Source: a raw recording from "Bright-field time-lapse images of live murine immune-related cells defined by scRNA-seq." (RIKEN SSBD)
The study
The depositors filmed single live mouse cells in bright field, then isolated them with an automated cell picker and profiled them by single-cell RNA sequencing, which gave each cell its type. One set covers three cell lines (T cell, leukemia, hematopoietic progenitor), the other primary blood CD4+ T, CD8+ T and B cells.

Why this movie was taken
It is one of many recordings in a collection linking live-cell images to sequencing-defined types, and was not chosen for a particular event. It shows one cell assigned to the leukemia line; the three lines were imaged as a mixture (inferred from the file name). Greyscale transmitted light, Nikon Ti2-E, 20x objective, one focal plane; brightness is optical contrast and depends on focus, not a reporter. 30 frames, 1 min apart, 0 to 29 min. The field is a 32 x 32 µm crop, enlarged 4x to 0.08 µm per pixel, with fixed contrast and no averaging. It appears re-centred on the cell in each frame (inferred), so travel across the dish cannot be read. No treatment or control is recorded; medium, temperature and substrate are unknown.

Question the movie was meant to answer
What do the outline, size and internal texture of this cell look like over 29 minutes, and do they change?

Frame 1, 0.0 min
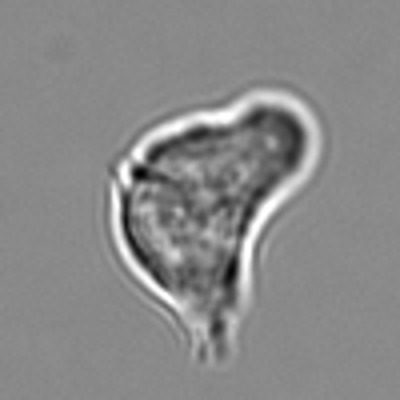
This is a single living mouse cell, assigned by its RNA profile to the leukemia line. Its shape should depend on a contractile actin-myosin cortex beneath the plasma membrane, on local actin assembly or pressure-driven blebbing that pushes the membrane out, and on whatever adhesions hold it to the dish. A large nucleus usually fills much of such a cell, with mitochondria, vesicles and granules packed around it. Left unattached and relaxed, blood-lineage cells tend to round up, so a departure from a sphere reports cortical activity or attachment. With no treatment recorded, the movie asks how stable outline, size and texture are over 29 minutes.

At the start the cell is clearly polarised, about 22 µm long including its processes. One end swells into a blunt, smooth, relatively organelle-poor lobe, while the opposite end tapers into short, thin processes that look like retraction fibres or a uropod-like tail, probably touching the substrate. A dense spot with a short internal streak marks a pinch on one flank, perhaps a membrane fold or a small attachment point. The granular interior and unbroken outline suggest an intact cell, but no nuclear boundary is distinct. Which end leads, if the cell is migrating, cannot be told from one frame.

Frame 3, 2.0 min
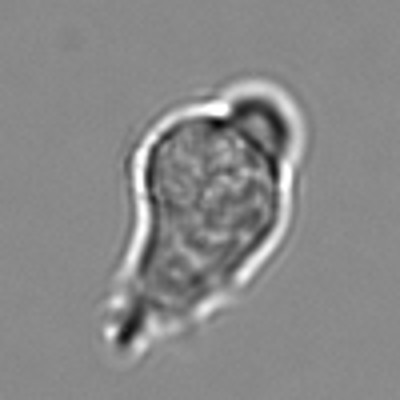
The cell is remodelling its surface within a minute at a time, so its cortex is active and the polarised shape at the start was not a fixed one. By 1 min it had broken into several rounded lobes, with a blunt knob where the thin processes had been, and one flank carried a thin, organelle-free veil with a ruffled margin, probably an actin-driven lamella, although a collapsing bleb could look similar. By 2 min the veil and side lobe are gone, and the cell is an elongated body ending in a narrow, dense tail with a ragged, beaded margin beside it.

The smooth lobe at the opposite end is present throughout. At 1 min it is a granular knob with a dark streak at its base; by 2 min it has shortened to a clear cap about 5 µm wide and 3 µm deep, behind a sharp dark arc where the streak lay. The cell is therefore probably drawing an existing lobe back in, with the arc as its basal fold. A new bleb could also have risen between frames: in other cells blebs expand in 10 to 30 s and retract over 1 to 2 min (PMC4632591). The flank streak I called a possible attachment now looks more like a fold or cortical constriction, since similar lines recur at lobe bases. The granular body remains intact, giving no sign of lysis.

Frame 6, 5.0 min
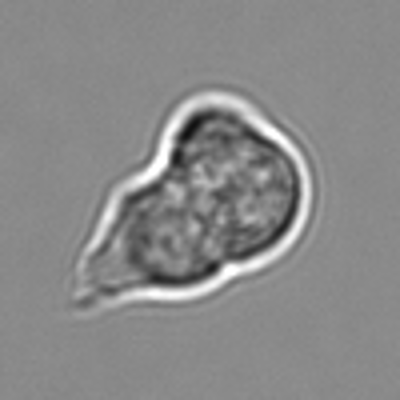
The cell keeps one blunt end and one narrow end while rebuilding mainly the narrow one, which fits repeated cycles of protrusion and cortical contraction along a fairly persistent axis. At the blunt end the clear cap loses its sharp inner arc by 3 min and merges into a smooth, granule-filled dome. That is how a lobe finishing its retraction would look; a bleb whose old inner cortex came apart remains possible, and the frames cannot separate the two.

The narrow end changes from a blunt foot, with a small blurred process at its other corner, at 3 min to a wedge at 4 min whose interior is much smoother than the granular body. By 5 min a granular lobe lies in the wedge's place, and only a thin organelle-free sheet beyond it is drawn to a point. Contraction of the body has probably pushed cytoplasm into the wedge within a minute. A tail tethered to the dish would be stretched into such a sheet, but the blunt form two minutes earlier suggests any attachment is intermittent.

The waist that indents both flanks at 5 min lies between the two granular lobes, about where the wedge's base was notched at 4 min. It is therefore probably the neck of the filled protrusion or a band of actomyosin contraction there; nothing yet shows division.

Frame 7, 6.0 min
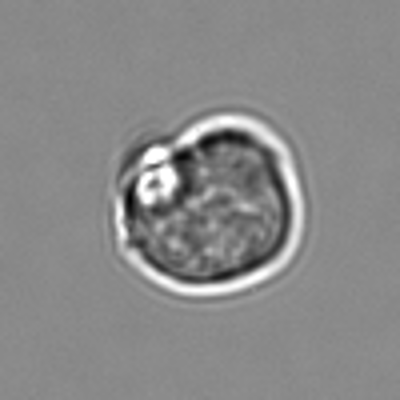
The cell has pulled itself into a compact, nearly round body within one minute, shortening from about 21 to 15 µm. The stretched tail sheet is gone, so any grip it had on the dish has probably let go or slackened, letting cortical tension draw the cell inward. The retraction is too fast to need growth or loss of cell material; some volume may simply have moved above or below the focal plane.

The paired waist has also disappeared, leaving only a shallow notch on one flank, so it was a transient constriction rather than a division furrow. Beside that notch, on the side that carried the tail, a very bright, dark-rimmed spot has appeared. The rim there is weak and doubled, with a thin crescent of membrane just outside it, so the tail's membrane may not be fully withdrawn. The spot is probably a knob or folded-back tail pointing out of the focal plane and focusing light like a lens, although a vacuole or attached particle could look similar. The rest of the interior stays granular inside the cell margin, which argues against lysis.

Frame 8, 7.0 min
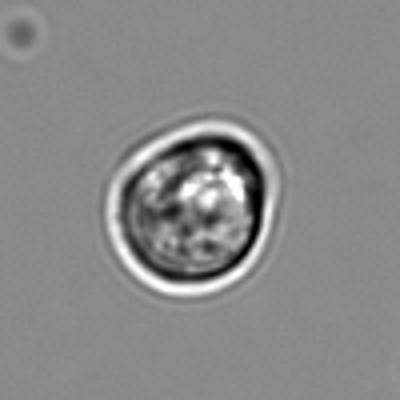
The cell has rounded up further, drawing its last notch into a continuous, slightly angular contour and shrinking its projected width from about 15 to 14 µm. Cortical tension no longer opposed by a stretched tail would do this. A smaller outline need not mean lost volume: the cell has probably become taller, which would also help explain the heavier dark rim and stronger internal contrast, although a focus shift could add to both.

The compact bright spot has gone from the former tail side, and several irregular bright patches now lie toward the opposite flank. That favours short-lived folds or knobs bending light above or below the focal plane over a fixed vacuole, but the cell could also have rolled and carried one structure round. The rim is faint and slightly bulged beside these patches, perhaps marking a new out-of-focus protrusion. Rounding alone does not indicate mitosis, as no chromosome plate is recognisable.

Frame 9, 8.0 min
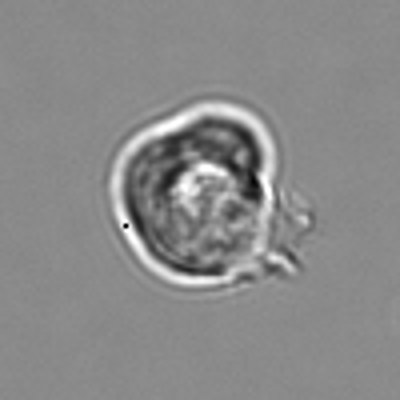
The cell has ended its brief rounding and is pushing out membrane again, so the compact form was a pause in remodelling and not a settled, relaxed state. A thin, organelle-free veil with an uneven margin and a short, finger-like process now extend about 3 µm from one flank, just beyond where the rim looked faint at 7 min. Actin assembly probably drives these thin ruffles, since a pressure-driven bleb would be rounder and smoother; membrane unfolding from the rounded surface could also contribute. Whether they grip the dish cannot be told.

Next to the veil, the body bulges into a broad lobe set off by a sharp notch and a shallower dent opposite. The scattered bright patches have become an arc near its base, which favours folds or overlapping surfaces over a fixed vacuole. The heavy dark rim has faded along the veiled flank, probably because the cell thins there, while granules stay inside, giving no sign of lysis.

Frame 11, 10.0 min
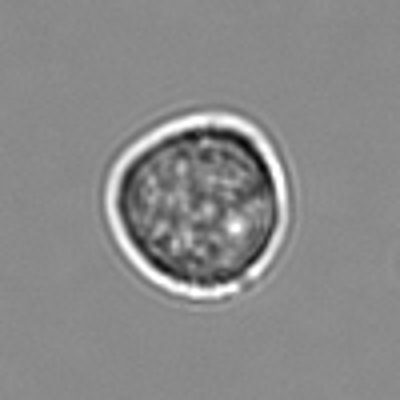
The cell has withdrawn its protrusions and rounded up again. The 8 min burst was therefore a brief interruption of rounding, and I was too quick to say that rounding had ended. The veil and finger-like process are gone within the first minute, leaving only a small bump on that flank, so any grip they had on the dish was weak or short-lived. The lobe smooths more slowly: a shallow notch and dense patch remain at its base at 9 min, and by 10 min cortical tension has probably drawn them into a nearly round contour about 14 to 15 µm across.

The bright arc breaks up with the lobe, giving way to finer, more even granularity, which strengthens the fold or overlap reading. One compact bright spot remains, perhaps a vesicle or another small knob. A tiny break in the rim near the former finger may be a residual or new protrusion; the granules stay contained, so it does not suggest rupture.

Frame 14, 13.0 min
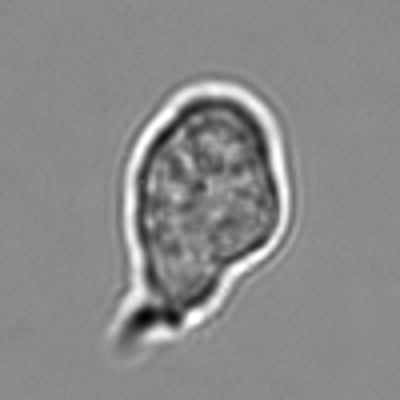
The cell leaves its rounded state and rebuilds a polarised, tailed shape, so its cortex still has the machinery to break symmetry. At 11 min it stays round, about 14 µm across, but a very bright, dark-edged structure appears near one margin. By 12 min that spot is gone and the margin is active at two sites about 6 µm apart: a straight, rod-like process about 5 µm long rises from a bright knob, and a second bright patch on the rim trails blurred streaks. The rod is probably an actin-bundled spike or a stretched tether; the streaks are probably thin processes lying out of focus.

By 13 min the rod is gone. Granular cytoplasm has moved into a tapering extension that ends in a dense, partly defocused tail, and total length is back near 22 µm. The extension lies nearer the streaked site, while the flank near the rod's site is indented, as if contracting there. The blurred streaks are therefore the likelier beginning of the tail, unless the cell rolled between frames.

The sequence favours a vertical protrusion over a vacuole for the bright spot. My earlier rounding account may therefore be too simple: the tail could sometimes have been tipped out of view rather than fully retracted.

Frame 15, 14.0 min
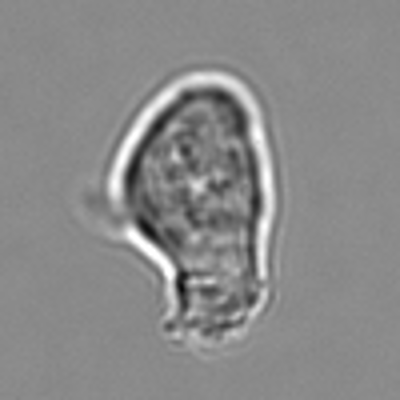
The cell has turned its narrow end from a tapered tail into a broad, frilled extension within a minute, keeping the opposite end as a smooth dome and its length near 22 µm. The extension is about 7 to 8 µm wide and ends in an irregular margin with fine dense points. Its rim is much weaker than the dome's, so the cell is probably thin there, perhaps flattened on the dish. Actin-driven ruffling fits this better than a bleb, which would be smooth and round, although a crumpling, retracting edge could look similar. Faint bands across the extension are probably membrane folds.

The dense tail is gone from this end, but a faint, out-of-focus process now projects from the opposite flank to the one indented at 13 min. It may be the same tail swung aside as the cell rolled, or a new protrusion. Calling the narrow end a tail was premature: it could be the front, though re-centring hides the travel needed to tell.

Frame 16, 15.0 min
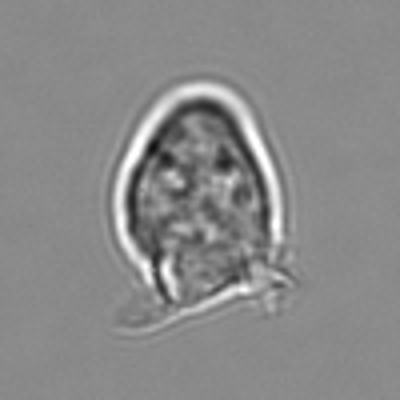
The cell has spread its frilled end sideways into a wide, thin sheet while drawing its body closer to that edge. The margin was about 7 to 8 µm wide a minute ago and now runs obliquely for about 15 µm, and total length falls from near 22 to roughly 20 µm. One side of the sheet is a clear, organelle-free veil reaching past the body; the other ends in short frills and spikes. A branched actin network probably pushes the smoother stretch and bundled filaments the spikes, which favours ruffling over the crumpling, retracting edge I had allowed. A sheet folding or tilting into view could also look like this.

The flank indentation has filled out, leaving a streak beside the veil that is probably a fold where thick body meets thin sheet. The separate flank process is gone, perhaps merged into the veil. The opposite dome stays smooth and granule-filled, so protrusion is concentrated at one end. That strengthens the case for this end as the front, without proving travel.

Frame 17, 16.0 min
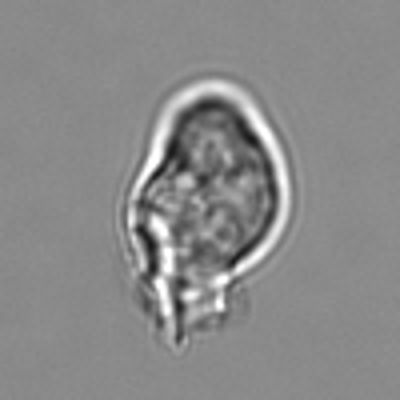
The cell has gathered its wide sheet into a narrow, pleated bundle within a minute, so that protrusion was not stable spreading on the dish. The frilled end shrinks from about 15 to 8 or 9 µm across, and the clear veil and side spikes give way to a dense, pointed process beside a short, blurred flap. The fold at the veil's base now runs roughly 10 µm, from the flank into the pointed process. The sheet has probably curled against the body as its actin network was pulled back, although a cell turning on its long axis would present the same sheet nearly edge-on.

The opposite dome stays smooth but narrows above a new shallow dent on the folded flank, perhaps where cortical contraction is squeezing the body. Total length recovers to nearly 22 µm and granules remain contained. My case for the frilled end as the front is now weaker, because a folded, drawn-out end would also fit a trailing tail.

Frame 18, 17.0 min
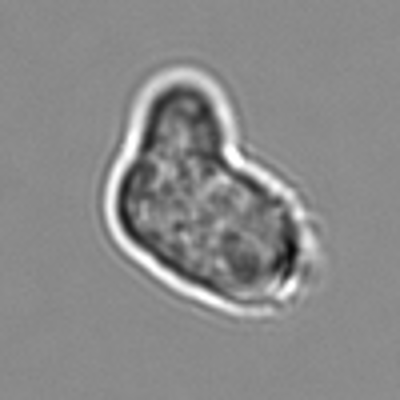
The cell is tightening around its smooth end, turning the broad dome into a knob about 8 µm wide joined to a wider, oblique body. A sharp notch has formed on the flank opposite the shallow dent seen at 16 min, and a weaker indentation remains on the dented side, so a partial belt of actomyosin contraction is probably squeezing the neck. Granules continue through the neck into the knob, which argues against a fresh, organelle-free bleb; a similar waist vanished at 6 min, so this need not be a division furrow.

At the other end, the pleated process and the long fold beside it are gone, leaving a short, blurred fringe beside a dense patch at the body's far corner. The cell has probably pulled most of that membrane in, or rolled it out of view. Overall length stays near 21 µm, but the body now bends away from the knob. Retraction here further weakens the frilled end as a steady front, without establishing the knob as one.

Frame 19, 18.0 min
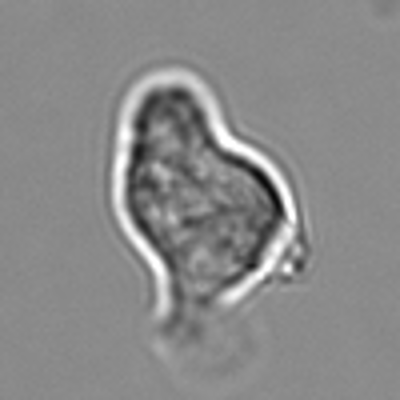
The cell has relaxed the squeeze around its knob and put out a new, broad, thin protrusion at the opposite end. The sharp neck notch has opened into a shallow curve and the facing flank is nearly straight, so the constriction was transient, which further weakens the furrow reading.

At the other end the strong rim stops on both sides of a gap about 4 to 5 µm wide, and a faint, rounded lobe fans out through it to about 9 µm across. A few dense patches sit at its base while the rest looks organelle-free. It is probably an actin-driven lamella flattening on the dish, because its edge is so weak, but its smooth, round outline would also fit a bleb lying out of focus.

The old fringe has condensed into a small cluster of bright and dark knobs at the body's corner, well to the side of this lobe. Membrane is therefore probably being retracted at one site while a neighbouring one protrudes, although rolling could contribute.

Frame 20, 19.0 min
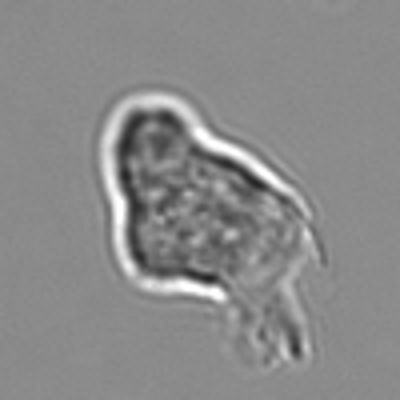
The cell has widened the opening through which its rounded lobe emerged and gathered thin membrane there into pleats. The strong rim still stops at almost the same distance along one flank from the opposite knob, about 24 µm now against 23 µm a minute ago. The opening has grown from 4 or 5 to 8 or 9 µm across, reaching the corner that held the knob cluster. Two neighbouring active patches have therefore probably merged, although a cell rolling on its long axis could expose more of one thin face.

From the opening a frilled bundle extends roughly 5 µm, with a dense rod along one side. The rod is probably bundled actin or a tightly folded pleat. If this is the faint lobe's own membrane, which its place suggests, its folding favours a thin lamella over a bleb.

The knob cluster is gone, and a fine, curved filament continues about 3 to 4 µm past the adjacent flank, perhaps a retraction fibre or a sheet seen edge-on. The opposite knob persists, with only a shallow waist and granules still contained.

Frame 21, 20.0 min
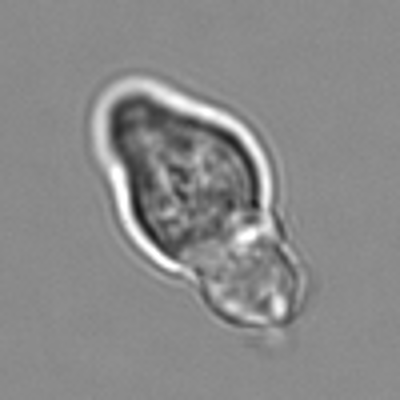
The cell has replaced its pleated, frilled end with a smooth, closed lobe about 8 µm wide and 6 µm long. The lobe holds fine texture and several bright patches, so cytoplasm has probably been squeezed into slack, folded membrane, as contraction elsewhere would do. That makes the end look more bleb-like than my lamella reading at 19 min allowed, although a thin sheet spreading and curling back could give the same outline. Its rim is thin and dark outside, unlike the body's thick bright rim, so the lobe is probably thinner or at a different height.

A notch on one flank and a very bright patch at the lobe's base suggest a fold or local constriction there. The long filament has shortened to a stub beside this notch, and only a faint blur remains beyond the lobe's tip, perhaps a leftover process. The opposite knob now tapers smoothly into the body, so its neck has relaxed further. Total length stays near 22 µm, with granules contained.

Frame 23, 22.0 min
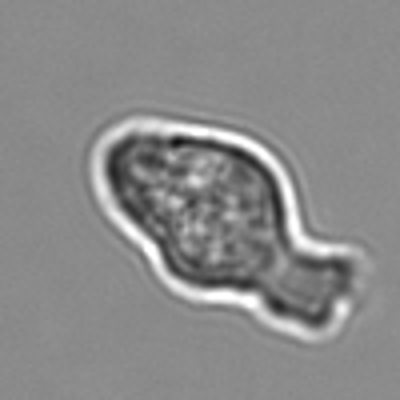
The cell reabsorbs one protrusion and builds a different one at the same end within two minutes. By 21 min the textured lobe has merged into the granular body, leaving a short, clear wedge and shortening the cell from about 22 to 19 µm. By 22 min a blunt, squared process about 5 µm wide and 5 to 6 µm long projects from that end, bringing the cell back to about 23 µm. It is nearly organelle-free, so an actin-rich network probably excludes granules. Its corners fit that better than a freshly inflated bleb, though a folded or tethered tail is possible, and the strong rim suggests it is thicker than the earlier veils.

At 21 min the opposite knob is also disturbed, with a notch, a frilled rim and a band of bright spots at its base. By 22 min only a dense speck and a smooth flank remain, suggesting a brief fold or constriction. This corrects my 15 min view that activity was concentrated at one end.

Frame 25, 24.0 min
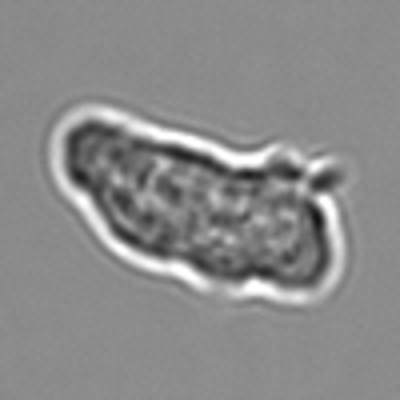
The cell is moving granular cytoplasm from its thick body into the end that was protruding, evening itself from a bulb with a stalk into a long body about 9 to 10 µm wide. At 23 min the filling is only partial: the formerly clear process is faintly mottled but still smoother than the body, while a very faint, rounded veil fans about 5 µm beyond its dark tip. So weak an edge suggests a thin lamella pushed by actin assembly, although a bleb out of focus remains possible.

By 24 min the veil is gone and a broad lobe with a strong rim occupies this end, as granular as the body. The cell is now at its longest so far, about 24 µm apart from faint veils, and covers more area than in any earlier frame, so it has probably flattened or come to lie along the focal plane. Contraction of the body probably drove the contents forward, and the veil may have been filled or pulled back. Small dense knobs at one corner are probably gathered membrane. The process at 22 min excluded organelles only briefly, so I leaned too hard there on a stable actin network. Protrusion followed by filling modestly favours this end as the front. The smooth opposite end persists, narrower.

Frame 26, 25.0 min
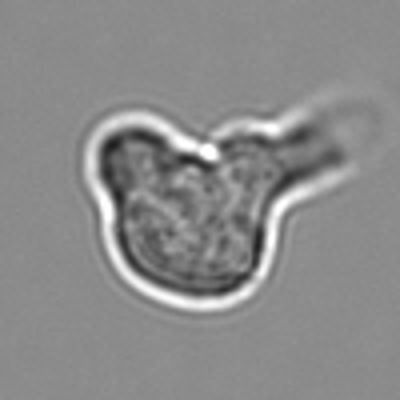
The cell has bent and gathered most of its granular contents into a broad central body, undoing the even, elongated shape of a minute ago. The shallow dent on one flank has deepened into a sharp cleft with a bright spot at its base, while the opposite flank bulges out smoothly. A local actomyosin contraction at the cleft would fold the cell this way and push cytoplasm toward the other side, although rolling could also bring a bend into view.

The granule-filled end lobe has merged into that body. From the corner that carried the dense knobs, a largely clear process now extends roughly 8 µm, its sides well defined near the body but fading into a faint, rounded tip. It is probably an actin-rich protrusion rising or sinking out of focus, though a tail stretched between body and dish fits too. Since the filling at 24 min reversed so quickly, it was weak evidence that this end is the front. The smooth opposite lobe persists and the granules remain contained.

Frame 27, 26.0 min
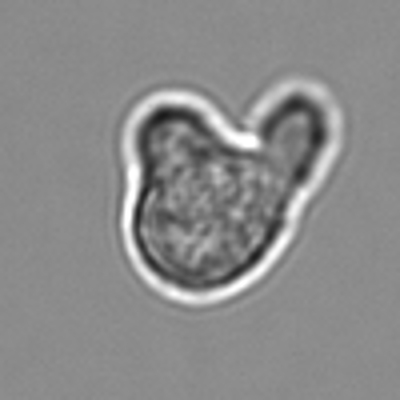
The cell has shortened its clear process into a smooth, closed lobe and swung it toward the opposite one, so the two now rise from the same side of a broad granular body. The process falls from about 8 µm to 5 or 6 µm, and its faint tip has become a rounded end with a strong, continuous rim. It has probably thickened as it retracted, or moved into the focal plane. It still holds few organelles, with granules stopping near its base. A pressure-filled bleb would look like this, though an actin-rich lobe could exclude granules too. The blunt end weakens the stretched-tail reading from 25 min.

The cleft persists with a wider floor and a bright band in place of the compact spot, while the angle beside the process has nearly straightened. Continued contraction at the cleft could fold the two ends together, but rolling would also change their apparent angle. Granules remain contained, and a one-sided cleft gives no support for division.

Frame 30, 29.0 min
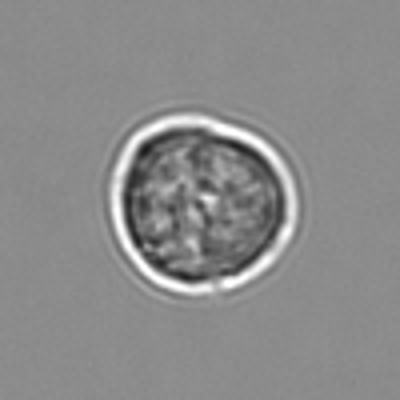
The cell has pulled both lobes into its body and rounded up again, so the bent, two-lobed shape was another passing state. At 27 min both lobes are short shoulders beside a narrower cleft, and the clear one is merging with the granular body. By 28 min the cleft has closed and the cell is nearly round, about 15 µm across against roughly 20 µm long at 26 min. Cortical tension probably drew the lobes in once protrusion weakened. Seeing them shorten favours true retraction, though tipping toward an end-on view may contribute. The cleft closed without splitting the cell, which rules it out as a completed division furrow.

At 29 min the cell stays round, with a shallow notch and a tiny rim break. Its granularity is as fine as a minute earlier, with one small bright patch near the centre, perhaps a surface fold or shifted organelle. Because the cell repolarised after earlier rounding, this need not be its resting state. Over 29 minutes, outline and projected size changed repeatedly, while the granules stayed contained, with no sign of lysis.

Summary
This leukemia-line cell repeatedly breaks and restores its own symmetry. Its outline probably reflects a balance between cortical actomyosin tension, which rounds and pinches it, and actin- or pressure-driven protrusion, with weak, intermittent adhesion possible. It began polarised, about 22 µm long (0 min), drew in a lobe at its blunt end and rebuilt its narrow end within minutes. Between 5 and 7 min it contracted to a compact body about 14 µm across, then briefly extended a veil and finger (8 min) before rounding again (9 to 11 min). It repolarised at 12 to 13 min and stayed mostly elongated until 26 min, reaching about 24 µm at 24 min. One end kept changing its protrusion: a frilled sheet (14 to 15 min), a pleated bundle (16 min), a faint lobe (18 min), pleats again at the same opening (19 min), a textured lobe (20 min) and a clear process (22 min). The other end was smoother but was pinched at 17 min and disturbed at 21 min. A cleft bent the cell at 25 to 26 min, then closed, and the cell was nearly round at 28 to 29 min. No division or lysis was seen.

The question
The movie answers this partly. For outline the answer is clear: it changes from tailed (0 min) to compact with a veil (8 min), pleated (16 min), two-part (20 min) and nearly round (29 min). Projected length ranges from about 14 µm (7 min) to 24 µm (24 min), leaving out faint veils, but one focal plane cannot show whether volume changes, since rounding probably makes the cell taller. Internal texture stays granular, without a distinct nucleus. Its contrast rose at 6 to 9 min, peaking at 7 min, but not in the rounding at 28 to 29 min, so rounding alone does not explain it; folds or knobs out of focus probably do. Organelle movement, surface folding, rolling and focus cannot be fully separated there. Re-centring hides travel, so the front remains unknown. Three other leukemia-line cells filmed the same way show that this behaviour is not universal: one also threw out tails and sheets around a mostly rounder body (about 13 to 22 µm), while two stayed nearly round (about 12 to 13 and 14 to 15 µm). Four cells cannot give proportions.

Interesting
1. The cell rounded near 6 to 11 min and 28 to 29 min, with a long polarised period between. This could mean alternation between contractile and protrusive states. I am confident of the shapes, but two episodes do not establish a rhythm, and tipping may contribute. Hours of 3D imaging with a myosin reporter, with and without a ROCK inhibitor, would test it, with adhesion imaged too, because ROCK inhibition elongated leukemic B cells, probably by impairing tail release (PMC9763939).

2. Clear protrusions gave way to granular lobes within one to two minutes (4 to 5, 22 to 24 min). Blebs may be maturing, or contraction may be pushing cytoplasm into lamellae; my confidence is moderate. Blebs in other cells expand in 10 to 30 s (PMC4632591), so one frame a minute can miss the decisive step. Membrane and F-actin reporters imaged every few seconds would show whether membrane first detaches from the cortex; Arp2/3 inhibition would test the lamella reading.

3. Folded membrane recurred mainly at one end (14 to 20 min), and the gap in the rim there kept nearly the same place along the outline from 18 to 19 min. This could be a lasting membrane reserve or uropod-like pole. My confidence is low because rolling confuses identity. Uncropped 3D tracking with a uropod marker such as ezrin, plus adhesion imaging, would show whether this pole persists and trails.

